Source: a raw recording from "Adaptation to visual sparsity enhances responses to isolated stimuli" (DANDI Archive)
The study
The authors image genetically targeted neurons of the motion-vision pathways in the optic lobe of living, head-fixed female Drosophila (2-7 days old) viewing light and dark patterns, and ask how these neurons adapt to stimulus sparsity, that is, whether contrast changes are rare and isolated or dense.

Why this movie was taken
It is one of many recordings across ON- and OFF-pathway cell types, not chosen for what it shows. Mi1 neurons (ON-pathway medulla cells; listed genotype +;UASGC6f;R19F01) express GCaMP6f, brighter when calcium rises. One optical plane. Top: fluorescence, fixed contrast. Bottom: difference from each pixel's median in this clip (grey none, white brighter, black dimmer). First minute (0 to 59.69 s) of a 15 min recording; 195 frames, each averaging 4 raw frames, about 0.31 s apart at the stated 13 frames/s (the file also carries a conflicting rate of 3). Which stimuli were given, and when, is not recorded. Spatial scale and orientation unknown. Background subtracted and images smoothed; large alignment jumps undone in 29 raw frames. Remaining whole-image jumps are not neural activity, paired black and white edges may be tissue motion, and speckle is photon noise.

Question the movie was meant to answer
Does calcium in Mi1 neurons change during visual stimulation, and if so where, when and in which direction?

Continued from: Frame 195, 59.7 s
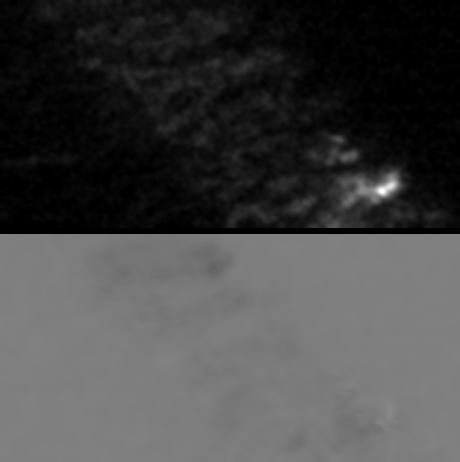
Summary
Each Mi1 neuron serves one visual column (PMC5435463). From other work, light hyperpolarizes L1, and Mi1 depolarizes as glutamatergic and GABAergic inhibition is relieved (PMC6845231), admits calcium and excites T4. In this movie Mi1 calcium rose in transients that usually faded within one or two seconds. Nearly all columns rose together just before 1 s and at 4.3 to 4.6 s. After that, activity crossed the column map in under about a second, in two alternating orders: far to margin near 8.0, 20.3, 32.3, 44.6 and 56.9 s, and margin to far near 12.9, 25.2, 37.2 and 49.8 s. Each order recurred every 12.0 to 12.6 s. Between passages, compact groups responded alone: the middle block at 34.5 s, the paired marginal swellings at 42.8 s, the marginal zone at 50.5 to 50.8 s and the far rows at 53.5 to 54.2 s. After the 12.9 s passage the arbors beside the bright neighbour stayed high to 15.1 s, outlasting the usual decay. By 59.7 s the population was at or slightly below median.

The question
Yes, with limits. Mi1 calcium clearly changes, mostly as increases from a low resting level. At 13.2 s far and middle arbors are strongly raised; at 26.2 s the same groups are fading. At 37.2 s marginal columns rise while far arbors sit below median, and one frame later activity has moved to the far end. No stimulus times are stored, but the 12 s repeat, and a second fly's Mi1 recording with rises at nearly the same times in its own first minute, make a shared timed visual stimulus the likeliest cause. An L5 recording's first minute did not match, so not every recording shares this timing. What was shown, and whether edges or patches, is inferred. At 59.7 s far arbors lie below median with the margin quiet; such dips probably reflect rest and a signal floor that fell during the minute, through bleaching or lower calcium. Tissue movement explains the bright neighbour's paired edges but not the regional gains, although image shifts cluster around the events. Adaptation to sparse versus dense contrast cannot be tested.

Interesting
1. Activity crosses the column map in alternating orders, each about every 12 s. This could reflect edges moving in opposite directions, or separate patches brightening in turn. Sequence and repeat: confident; shared stimulus: fairly confident; edges: moderate. Test: align with stimulus records, map each arbor's receptive field, and image faster.

2. Active groups can have sharp borders, as at 13.2, 50.8 and 53.8 s, and their reach varies between passages of the same order: the columns nearly skipped at 13.2 s responded strongly at 37.5 s. Retinotopy and a changing stimulus could suffice, or lateral inhibition or adaptation could sharpen the border. Border: fairly confident; inhibition: speculative. Test: present single bars of varied width, with and without blocking GABA receptors or glutamate-gated chloride channels.

3. Parallel neurites, presumed axons, brighten with the arbors, most clearly at 13.2 and 32.3 s. Calcium may enter along the whole cell, though arbors may differ in timing or adaptation. Co-brightening: fairly confident; axon identity: moderate. Test: label single Mi1 cells and compare calcium with voltage in each layer.

